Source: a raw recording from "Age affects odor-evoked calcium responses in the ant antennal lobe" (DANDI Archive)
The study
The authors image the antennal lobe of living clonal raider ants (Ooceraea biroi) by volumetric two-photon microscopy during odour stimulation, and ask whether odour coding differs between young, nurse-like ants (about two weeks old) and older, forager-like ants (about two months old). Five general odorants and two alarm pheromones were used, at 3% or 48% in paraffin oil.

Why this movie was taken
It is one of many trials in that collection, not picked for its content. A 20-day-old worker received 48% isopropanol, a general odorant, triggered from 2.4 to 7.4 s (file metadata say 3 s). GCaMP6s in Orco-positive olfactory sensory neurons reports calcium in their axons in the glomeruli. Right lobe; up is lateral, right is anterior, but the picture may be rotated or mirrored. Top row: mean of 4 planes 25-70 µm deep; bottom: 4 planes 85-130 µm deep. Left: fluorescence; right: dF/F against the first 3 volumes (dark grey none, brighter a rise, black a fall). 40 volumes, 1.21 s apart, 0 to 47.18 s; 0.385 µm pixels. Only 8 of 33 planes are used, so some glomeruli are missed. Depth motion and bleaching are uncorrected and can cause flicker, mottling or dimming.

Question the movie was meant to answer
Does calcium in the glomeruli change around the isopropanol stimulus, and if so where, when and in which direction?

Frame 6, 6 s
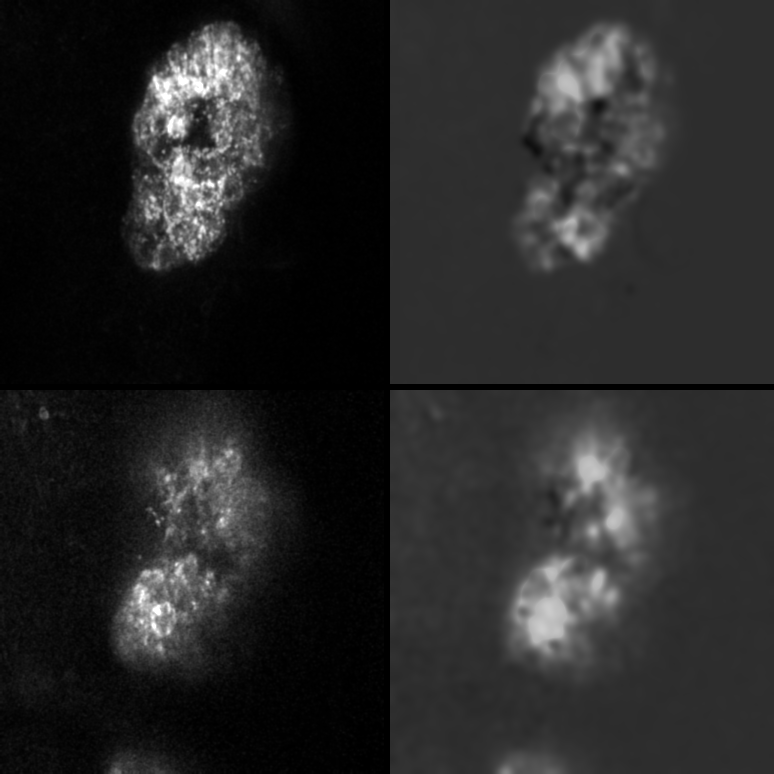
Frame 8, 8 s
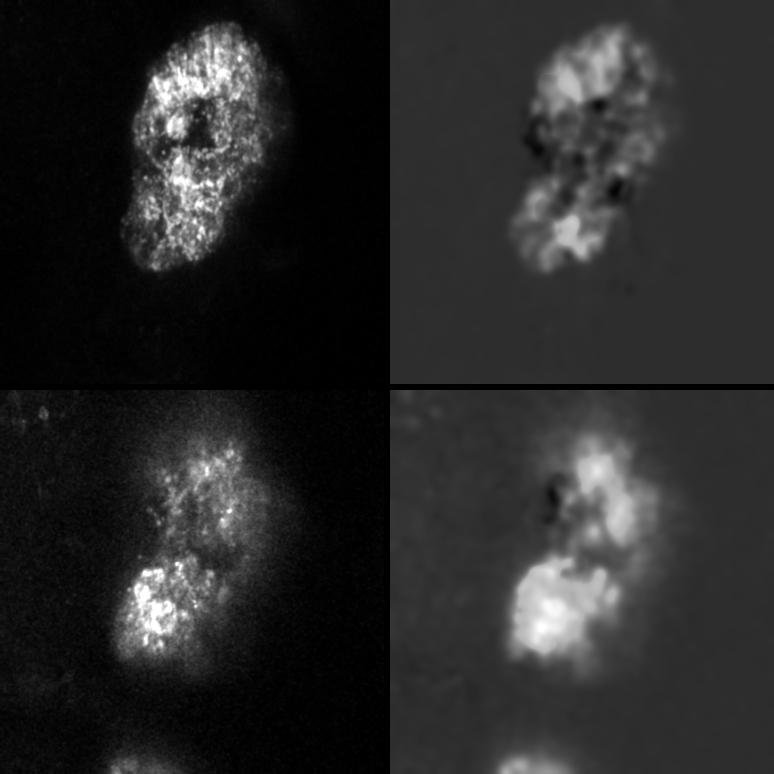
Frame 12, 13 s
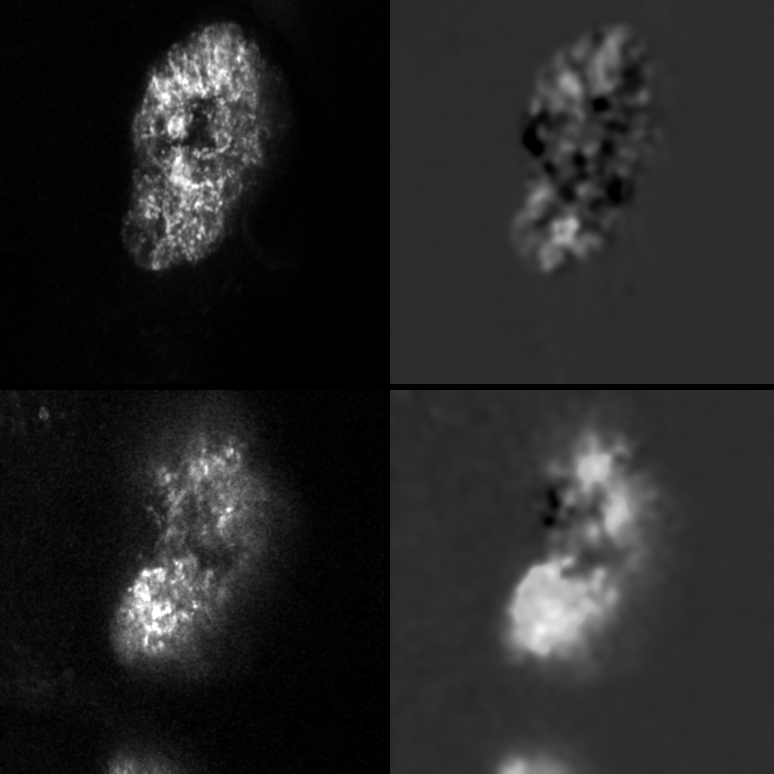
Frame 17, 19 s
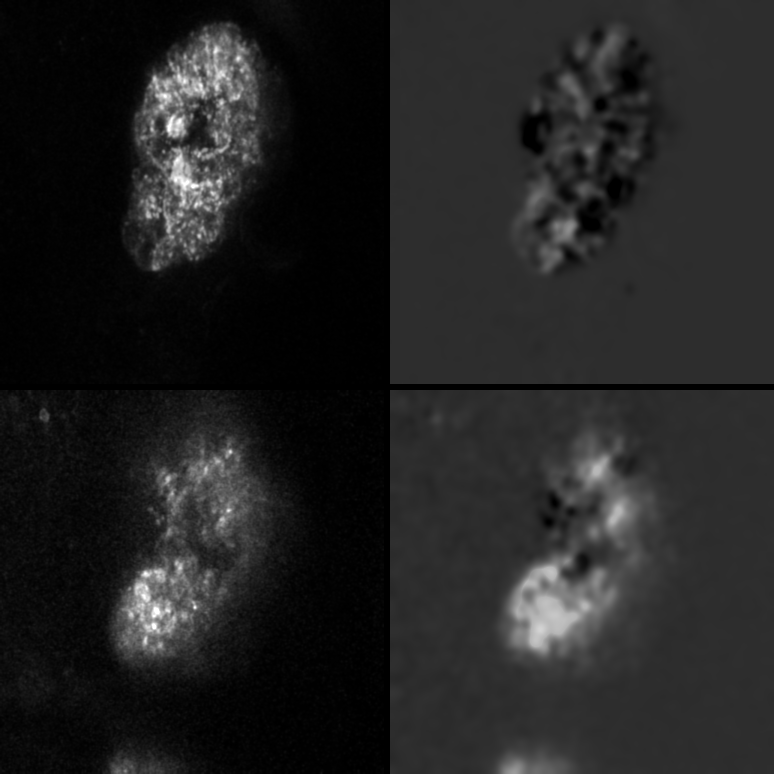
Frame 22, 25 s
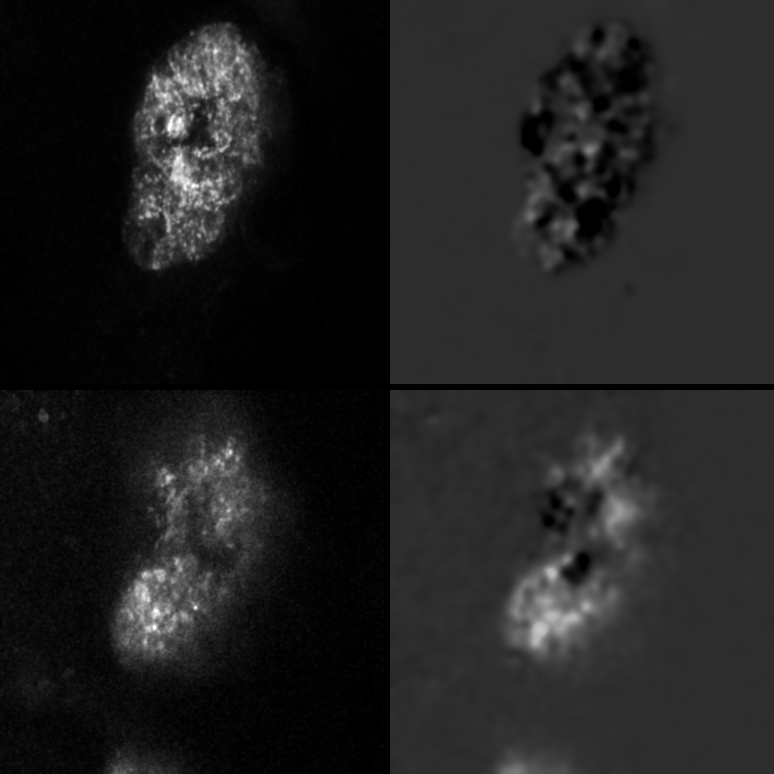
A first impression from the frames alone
Deep sensory terminals hold a post-odour plateau while shallow terminals already fade. Seen: shallow gain peaks near 7-8 s and is mostly gone by 19 s. The deep medial cluster stays near its peak to about 11 s, beyond the trigger offset (or a 3 s pulse), and is still clearly raised at 25 s. Known: all these axons carry the same indicator, so simple GCaMP6s decay should not differ so much, although a large or saturating calcium load slows it. Inference: deep receptor types may keep firing on residual isopropanol, adapt less, or clear calcium more slowly, for example through store release. A lasting odour trace in receptor terminals could mark a recent odour for downstream neurons.

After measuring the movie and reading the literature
Deeper ant smell terminals respond later and longer
When young clonal raider ants smell strong isopropanol, calcium in most of the deeper smell-nerve endings of the antennal lobe rises about a second or more later and outlasts the shallower endings by several seconds, in four of four isopropanol recordings from three ants; the cause is untested.

Isopropanol raised calcium in olfactory receptor axons across much of this young ant's antennal lobe, but not with one time course. The cause could not be tested: the odour was not measured, and single glomeruli, solvent control and drugs were not available.

The shallow ends of the lobe peaked at 7.3-8.5 s and fell at once. The deep medial cluster stood at 115-119% above baseline from 8.5 to 10.9 s, then declined steadily, still 39% up at 25 s. The observation is there, though 'plateau' is generous and the deep lateral region is intermediate.

Part of the contrast is a falling shallow baseline. Even with all that loss assigned to odour onset, 151 of 156 deep blocks kept more of their peak at 15.7-18.1 s than the shallow median, and 147 of 156 rose later, over four recordings from three ants. Blocks share an ant, so the sample is three animals. Matching peak dF/F preserves both effects, and 51 of 62 matched deep blocks lag by more than plane timing could explain; ant C contributes only two. Averaging four planes blurs glomeruli but should shrink such a difference.

Larger calcium loads alone are not enough. In ant A the deep medial region responded half as strongly in the repeat trial yet kept no less of its peak (0.76 against 0.68). Load still matters: persistence grows modestly with peak (r 0.0-0.4), and shallow responses in that ant faded faster when weaker. Imaging depth alone is not enough either, since the deep lateral tip in ant A faded faster than its deep neighbours, which is also why only 62-64% of matched pixel pairs favour slow deep decay in the repeat.

Late onset with late offset suggests slower integration, since higher sensitivity to lingering odour predicts an earlier rise. Low-pass filtering the shallow trace beats a saturating memoryless map in three recordings; in the main movie the map wins under linear baseline correction and loses under the extreme one. The filter constant is poorly fixed.

My reading is that regions with different receptor-axon kinetics occupy different parts of the lobe for strong isopropanol in young ants (about 60%). Resting calcium, adaptation, inhibition, stores and odour access remain open; a memory role is speculation. Neither other odour tested the contrast.

The source paper reports broad isopropanol responses and by caption plots six glomeruli; I found no shallow-deep comparison. Prolonged, glomerulus-dependent calcium in fly receptor axons is known (PMC5960692), as are varied ant projection-neuron time courses (PMC2841603). What remains new is the zoned arrangement in ant receptor axons, so a new case of a known kind; an earlier ant paper could not be opened.

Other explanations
1. Bigger or saturating calcium load slows GCaMP6s decay: contributes; 18% as main cause. For: r 0.0-0.4 between peak and decay within panels; shallow in ant A faded faster when weaker; the saturating map wins in the main movie under linear correction. Against: gap at matched peak in 4/4; half-size deep medial response did not fade faster; saturation should not delay the rise. Not excluded: different resting calcium, since matching dF/F does not match calcium.

2. Residual odour with higher deep sensitivity (14%). For: ant C is slow in both layers, as if clearance differs; the odour was not measured. Against: higher sensitivity predicts earlier, not later, rise (147/156 blocks rise later).

3. Bleaching or depth motion (5%). For: shallow baseline falls; baseline pattern correlation drops to 0.64-0.87 after 7 s in the main movie; a motion jump at 21.8-24 s makes the repeat's absolute half-decay times unreliable. Against: the 15.7-18.1 s measure precedes the jump, holds under extreme correction, 3 ants.

4. Display, averaging or optical mixing (3%). Four-plane averaging and scatter mix fast and slow glomeruli, which should shrink the contrast, not make it; they do prevent assignment to single glomeruli. Sampling planes at different times within a volume could give up to about 0.45 s lag (inference), less than in 51 of 62 matched blocks.

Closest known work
Nearest opened: PMC5960692. Drosophila ORN axons show on, off and prolonged time courses across glomeruli (prolonged about 27%); post-odour ORN patterns were not reproducible or odour-specific. Same: prolonged calcium in receptor axons, differing by glomerulus. Differs: fly, GCaMP1.3, PID-checked pulses, no depth zoning reported in the passages read. Left as new: the fast and slow regions separate largely by depth in an ant, with late onset, in 4 of 4 recordings (3 ants); the map repeated in the one ant tested twice.

PMC2841603 (opened): Camponotus fellah projection neurons range from phasic to prolonged tonic by glomerulus and odour, some peaking after offset. Differs: second-order neurons, 1 s pulses.

PMC3499765 (opened): Drosophila OSN speed and adaptation depend on receptor family (OR vs IR). Differs: spikes; labelled ant neurons are all Orco-positive.

PMC3226658 (opened): 5 s odours add a slightly delayed store-dependent component in fly ORN terminals. Possible mechanism, untested here.

PMC6581506 and PMC4994068 (opening only): terminal calcium can be sustained unlike antennal firing; presynaptic GABA receptors sharpen sustained responses.

The earlier ant imaging paper (reference 18 of the source) could not be opened under the id tried and may hold relevant traces.

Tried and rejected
- Shallow 'mostly gone by 19 s': partly a falling baseline; 16-32% of the corrected peak remains.
- Unmatched onset comparison: replaced by a peak-matched one with a 0.45 s timing allowance.
- Amplitude as sole cause: not supported by matched peaks or the weaker trial's deep medial region, though it contributes.
- Imaging depth as sole cause: weakened by the fast deep lateral tip, one ant.
- Scaled or delayed shallow trace: poorer than low-pass in 4 of 4. Saturating map: poorer in 3 of 4, and better in the main movie under linear correction.
- Repeat trial's absolute half-decay: unreliable, motion interpolated; the 15.7-18.1 s measure used instead.
- 4-methyl-3-heptanol hot spot peaking near 12 s: one noisy spot chosen by its peak, with motion.

